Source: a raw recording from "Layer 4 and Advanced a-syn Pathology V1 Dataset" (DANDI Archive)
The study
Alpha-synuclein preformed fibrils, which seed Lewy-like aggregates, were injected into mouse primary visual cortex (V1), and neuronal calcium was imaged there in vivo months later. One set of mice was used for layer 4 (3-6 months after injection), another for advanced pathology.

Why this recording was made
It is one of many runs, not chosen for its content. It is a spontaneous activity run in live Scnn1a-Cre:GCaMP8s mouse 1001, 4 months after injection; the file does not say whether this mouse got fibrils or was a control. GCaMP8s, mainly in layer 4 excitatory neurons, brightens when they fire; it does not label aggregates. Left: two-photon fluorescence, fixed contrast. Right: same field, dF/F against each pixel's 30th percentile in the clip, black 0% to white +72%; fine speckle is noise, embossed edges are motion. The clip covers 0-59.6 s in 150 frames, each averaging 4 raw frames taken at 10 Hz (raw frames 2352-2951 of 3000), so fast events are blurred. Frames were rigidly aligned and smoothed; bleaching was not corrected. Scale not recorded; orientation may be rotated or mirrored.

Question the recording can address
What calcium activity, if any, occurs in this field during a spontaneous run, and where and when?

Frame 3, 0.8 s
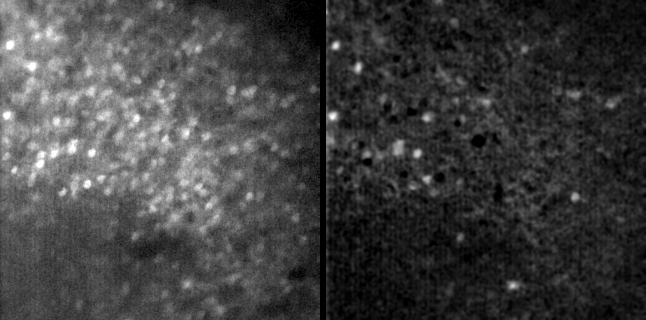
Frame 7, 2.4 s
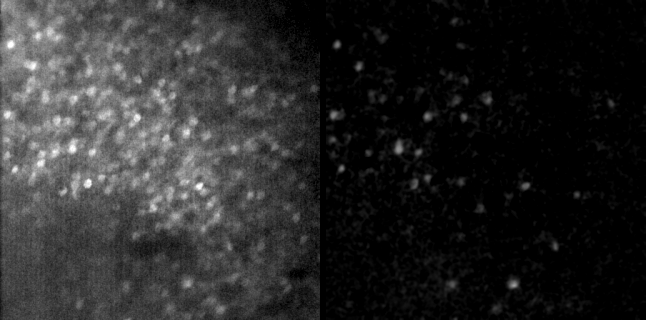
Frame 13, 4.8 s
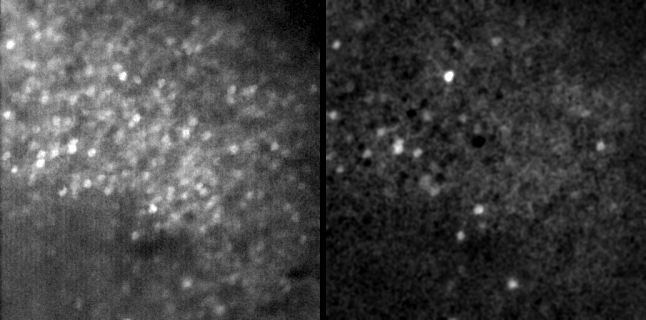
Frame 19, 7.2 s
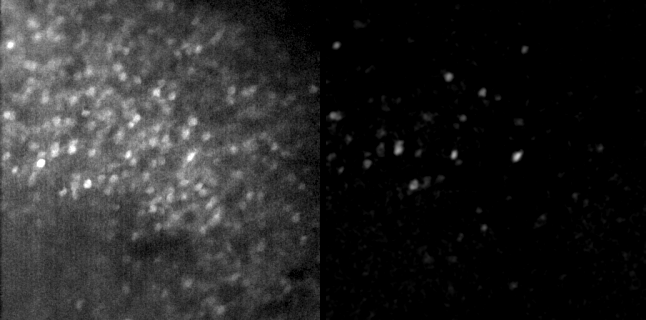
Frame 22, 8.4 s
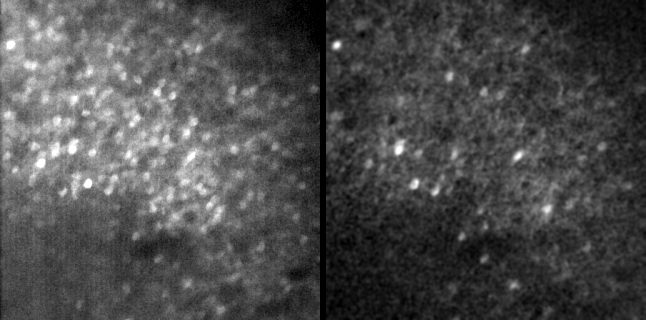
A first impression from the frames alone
Many somata that sit below their own baseline early are the ones that fire strongly later. The notes treat the early dark spots as quiet cells unmasked by a brighter background. Comparing positions by eye, several coincide with later active cells: the mid-field soma that is brightest at 19.6 s, the recurrent cell below the upper soma (bright at 20-22, 38-44 and 53-59 s), the neighbour above the upper soma (33-35 s), a bright cell on the densely labelled side (37-46 s), and probably the persistent dense-cluster cell (from about 42 s). A dark spot therefore seems to mark a cell with a wide dynamic range in a silent phase, not an inert one. The plain explanation is statistical: a cell with frequent or lingering activity has a 30th percentile above its true floor, so it looks dark when silent. But some of these cells are obviously bright for only a few seconds, so their resting fluorescence may also step up after recruitment, through slow calcium retention, low-rate firing or a slow depth change.

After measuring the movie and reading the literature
Nine early-dark cells are mostly not-yet-firing cells
In this one clip, 9 of 243 brain cells look darker than their own reference level at the start and tend to vary strongly later, largely because that reference level was raised by their later firing, although a small part of the early darkness is not explained by that alone.

What could not be tested comes first. The decisive checks, a baseline from outside this minute and a depth reference, were not available, because only the excerpt was supplied and this mouse's other movies show different fields. The cause of anything left over is therefore open.

Layer 4 cells here fire in episodes lasting seconds. Nine of 243 somata sit clearly below their own baseline at 0.8 and 4.8 s. They are low throughout the first five seconds and rise together at about 5-6 s; the two frames look special because a brighter background lifts the surroundings off the black display floor. The 12 darkest cells have unusually wide later activity, rank 0.85 against 0.66 for shifted traces. The reverse does not hold: of the 49 most variable cells, seven were dark and 16 already bright, and over all cells there is no correlation. Of the five cells the first reader named, two are dark at both times.

Much of this is expected. The baseline is the 30th percentile of the same minute, so a cell bright for much of it reads negative when silent. With a 5th-percentile baseline no cell qualifies as dark, and shifted or simulated traces with no special order already show a weaker association. Baseline inflation tracks dynamic range in all five other movies. That activity hides a neuron's true floor is known (PMC11017743).

It is not the whole account. The ranking stays above its null with a low baseline taken only from later frames (0.72 against 0.53). The dark group also fails, slightly, to come back to its early level: a median step of +0.010 where the null gives -0.027, and with longer windows 4 of 12 cells step by more than 0.04, null 0.6. Individually, 9 of 12 return within 0.03 by the lenient 2-s measure but 6 of 12 by the longer one. Over the whole field only 2 of 243 cells show a step, no more than in other windows.

I read the excess as one opening epoch in which several episodic cells were fully silent together, which they were not again later. A slightly raised floor in a few cells is a live minority reading, and depth drift is not excluded: neighbours of (142,153) do not follow it, but structure changes a little near 19 s. The effect at the clip's start repeats in only 2 of 5 other movies, which speaks against a general rule. The dark somata in the last two frames come from added light. This mouse's treatment is unrecorded, so nothing here bears on fibrils.

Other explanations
1. Slightly raised floor after recruitment (incomplete decay, low-rate firing or calcium retention). About 20% as a contributor in a few cells; low as a general rule. For: group step above null, (142,153) +0.06 and (123,14) +0.07, and inactive cells drift the other way (about 0.034 to 0.016). Against: with 2-s means 9 of 12 dark cells return within 0.03 (6 of 12 with 4.8-s means); whole-field counts (2 of 243) match other windows of the clip (0-2) and other movies (0-2). Low-rate firing and retention cannot be told apart at 2.5 frames/s.

2. Slow depth drift. About 10%. Against: stable sharpness, shifts at most 0.55 px, and none of eight neighbours of (142,153) shares its course. For: structural similarity to the first block falls from 0.975 to 0.953 near 19 s, close to when (142,153) brightens. No z-reference, so not excluded.

3. Neuropil over-subtraction. Under 5%: the dip is present in quiet frames without subtraction. Against my reading: at frames 3+13 themselves, coefficient 0 gives only 0.63 and 0.5-0.7 give 0.71.

4. Additive light. Explains frames 149-150 only; those frames were excluded from the trace tests.

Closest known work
Nearest: PMC11017743 (opened, passages only). In sensory ganglion neurons, lidocaine silenced spontaneous firing and revealed the true baseline calcium of spontaneously active cells; its Discussion says baseline fluorescence should already be raised in a spontaneously active neuron. Same: activity hides a cell's floor. Differs: peripheral neurons, drug silencing, no in-clip percentile map.

PMC8032960 (opened, passages only): the choice of F0 strongly changes calcium event detection and amplitude. Same: baseline choice shapes results. Differs: its negative mean amplitudes are attributed to possible bleaching; no test of later activity in below-baseline cells in the passages read.

PMC8643497 (opened, passages only): layer 2/3 imaging after striatal fibrils, 8th-percentile baseline, more spontaneous activity and synchrony. Differs: layer, injection site, time; no dark-cell analysis in the passages read.

Left as new: only a small, unexplained floor step in a few cells of one clip.

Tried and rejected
Rejected after this check: my claims that changing the baseline removes the association and that frames 3+13 are raised in 4 of 5 other movies; against proper nulls the association partly persists and repeats in 2 of 5. My earlier return test used the lowest of many later windows, which favours return; it was rerun with held-out early frames, longer windows and a null. 

The strict dark threshold gave 6/6 dark cells in the top fifth and brightness-matched p 0.034, but too few cells in most windows, and its shift null crashed. The right-panel blob search also picks up noise. Registration of this mouse's other movies failed. Time reversal gives a weaker association (0.70, 5 cells) and no floor step (median -0.023, 0 cells). 

Could not be run: all 3000 raw frames, a baseline from outside the clip, a depth reference.

Processing: the in-clip 30th percentile and black clipping at 0% create the look of the spots; 4-frame averaging blurs events; the one-minute excerpt could by itself produce the shared quiet start and hide any later return.

